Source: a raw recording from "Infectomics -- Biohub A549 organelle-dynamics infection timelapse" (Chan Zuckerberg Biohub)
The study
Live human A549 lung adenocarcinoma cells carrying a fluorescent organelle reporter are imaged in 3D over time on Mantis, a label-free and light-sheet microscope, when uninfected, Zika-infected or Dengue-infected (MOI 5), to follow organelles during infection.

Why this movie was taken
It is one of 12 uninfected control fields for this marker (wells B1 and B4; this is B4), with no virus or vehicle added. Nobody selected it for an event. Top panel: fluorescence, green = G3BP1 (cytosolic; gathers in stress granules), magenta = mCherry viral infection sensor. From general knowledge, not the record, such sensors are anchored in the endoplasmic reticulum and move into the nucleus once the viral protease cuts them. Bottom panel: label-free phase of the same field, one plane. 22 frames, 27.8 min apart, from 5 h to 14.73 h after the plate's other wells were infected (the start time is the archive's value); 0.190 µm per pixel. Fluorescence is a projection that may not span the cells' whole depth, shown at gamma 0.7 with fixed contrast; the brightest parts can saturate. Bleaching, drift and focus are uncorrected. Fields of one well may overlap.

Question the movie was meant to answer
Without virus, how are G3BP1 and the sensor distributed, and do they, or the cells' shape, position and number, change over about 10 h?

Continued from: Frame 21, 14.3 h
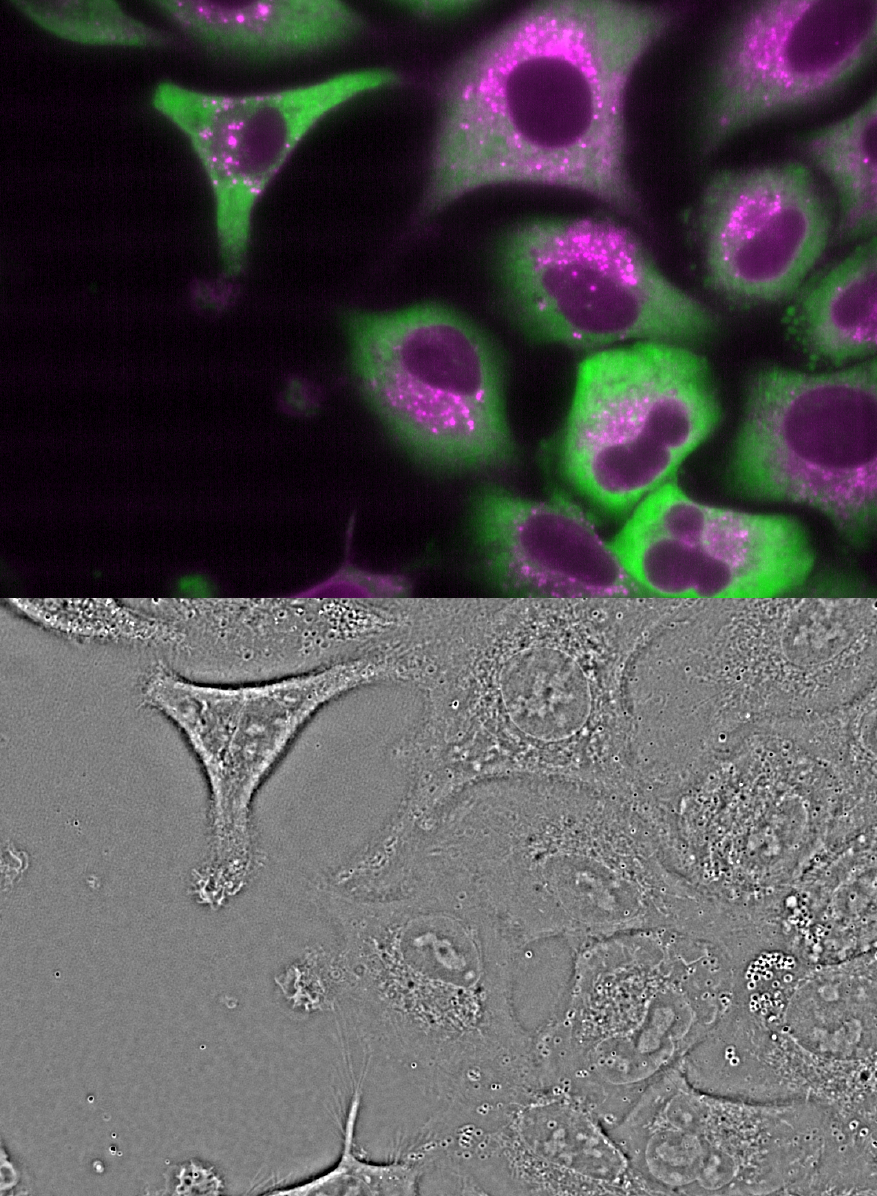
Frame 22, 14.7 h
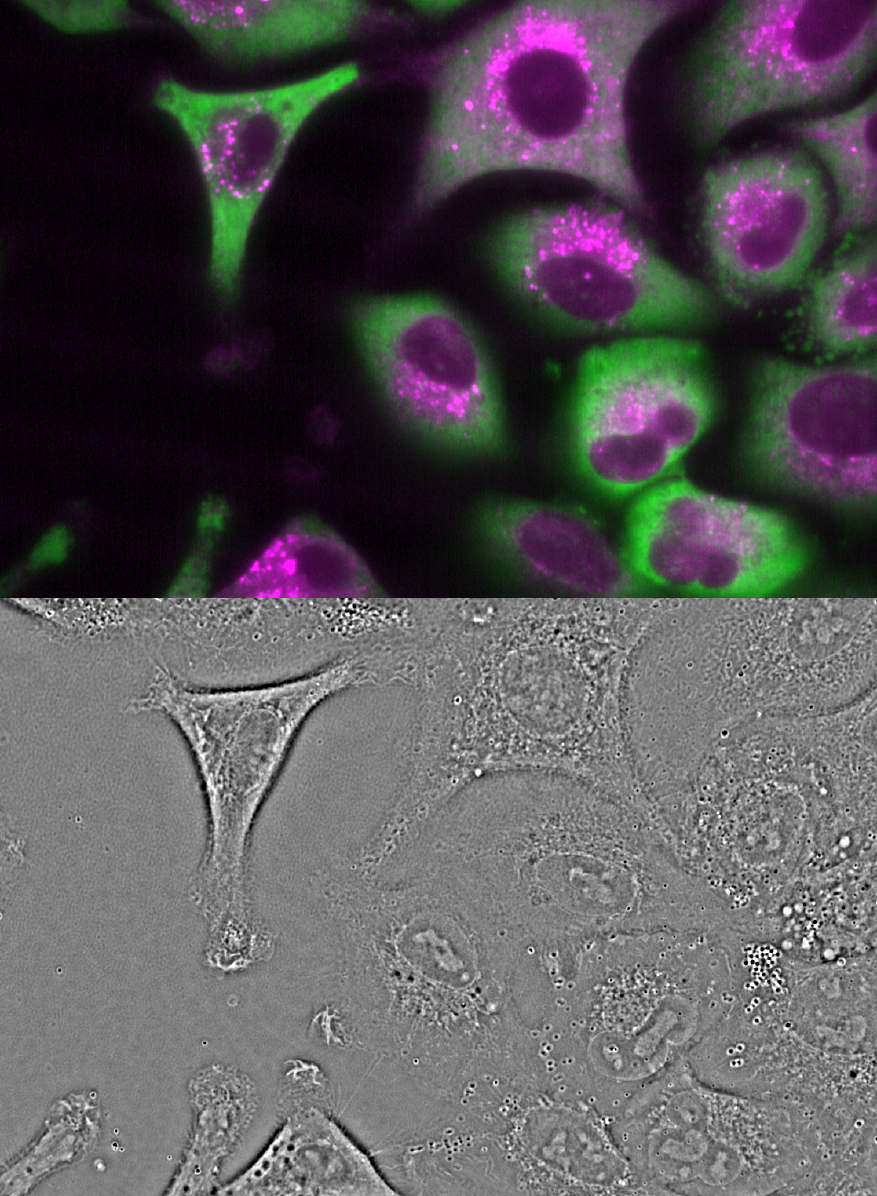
The low-G3BP1 cell resumes its advance. Its nucleus and sensor puncta re-enter from the lower edge behind a blunt front, with a faint ruffled tip ahead where only a filament and retraction fibres remained. The 14.3 h collapse was therefore a pause. Protrusion and rear contraction probably alternate as adhesions fail and re-form. Two other G3BP1-containing processes with ruffled tips enter the open space from cells below, one advancing roughly 20 µm in 28 minutes.

The spindly cell's process lengthens by about 12 µm with its ruffle still attached, supporting real protrusion, while the arm towards its neighbour shortens.

The lobed daughters keep irregular nuclei, and a G3BP1 spot is still clear in one of them; the other's is no longer distinct, probably because focus has shifted. Small differences in nuclear sensor fit the same focus change, since G3BP1 signal also rises over several nuclei. Over about ten hours without virus, division, spreading and migration thus redistribute sensor puncta, and smaller or thicker cells show more sensor signal over the nucleus together with more G3BP1. There is no visible shift of sensor into nuclei and no many-granule stress response.

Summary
These uninfected A549 cells keep cycling and migrating while G3BP1 stays dispersed in the cytosol, as expected when translation is not broadly stalled. Three cells complete division: the rounded cell between 5.0 and 5.9 h, the multilobed cell by 8.7 h and the central cell by 9.6 h. The low-G3BP1 cell rounds at 10.1 h and re-spreads by 10.6 h, probably another division, although no sister is seen. In each completed division the envelope barrier is lost, G3BP1 surrounds the chromosomes, and nuclei that exclude it re-form within one or two frames. Daughters then flatten over the next hour or more, and most gather their sensor puncta beside the nucleus, probably around the microtubule-organising centre. The multilobed cell's daughters keep irregular nuclei to 14.7 h. Cells beside the open area protrude and retract: the low-G3BP1 cell extends by 12.4 h, collapses by 14.3 h and resumes by 14.7 h, while the spindly cell lengthens its process from 13.8 h.

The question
Partly answered. Without virus, G3BP1 is cytosolic, varies between cells and forms no visible stress-granule response (5.0, 7.3, 10.1, 12.9 and 14.7 h). The exception is a single juxtanuclear spot in the multilobed cell (to 7.8 h), absent at mitosis, with similar dimmer spots in one daughter from 10.6 h and the other from 12.9 h. Sensor is mostly perinuclear puncta with dim nuclei. It rearranges with division and migration. Sensor over the first division's better-seen daughter nucleus stays roughly 1.5 to 2 times that of a large spread cell from 5.9 to 14.7 h; over the central cell's daughters it falls as they spread (10.1 to 11.5 h). G3BP1 signal over the same nuclei follows, so cell thickness is the likelier cause. In a Dengue-infected field of this dataset the brightest nuclei reach about five times these levels by 14.7 h. Shape and position change clearly. Division adds cells, but traffic across the borders prevents a reliable count. One field, with uncorrected bleaching and focus, cannot establish a population baseline.

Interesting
1. The multilobed cell divides and both daughters have lobed nuclei, one alternating between paired profiles and a single curve (10.6, 12.9, 13.8 h). This could reflect chromosome missegregation or an inherited envelope or lamina defect. The inheritance is clear, the cause unknown. Live H2B and lamin imaging with karyotyping would separate these.

2. The same cell line carries a single G3BP1 spot beside the nucleus that disappears at mitosis and is seen again in both daughters. It could be a condensate that dissolves and re-forms, G3BP1 gathered near the centrosome, or an aggregate moving in and out of focus. The reappearance is clear, the identity a guess. Co-labelling for centrosomes, poly(A) RNA and a second granule protein, with full-depth imaging through mitosis, would test it.

3. Sensor puncta divide unevenly: the central cell's daughter away from the open space receives about two and a half times the puncta area of its sister (9.6 to 10.1 h) and still has about twice as much at 14.7 h. If they are lysosomes holding degradation-resistant mCherry, daughters may inherit unequal degradative capacity; aggregates would mean unequal protein burden. The inequality is clear in this projection, the identity a guess. LAMP1 and ER co-labelling with volumetric counts would test it.

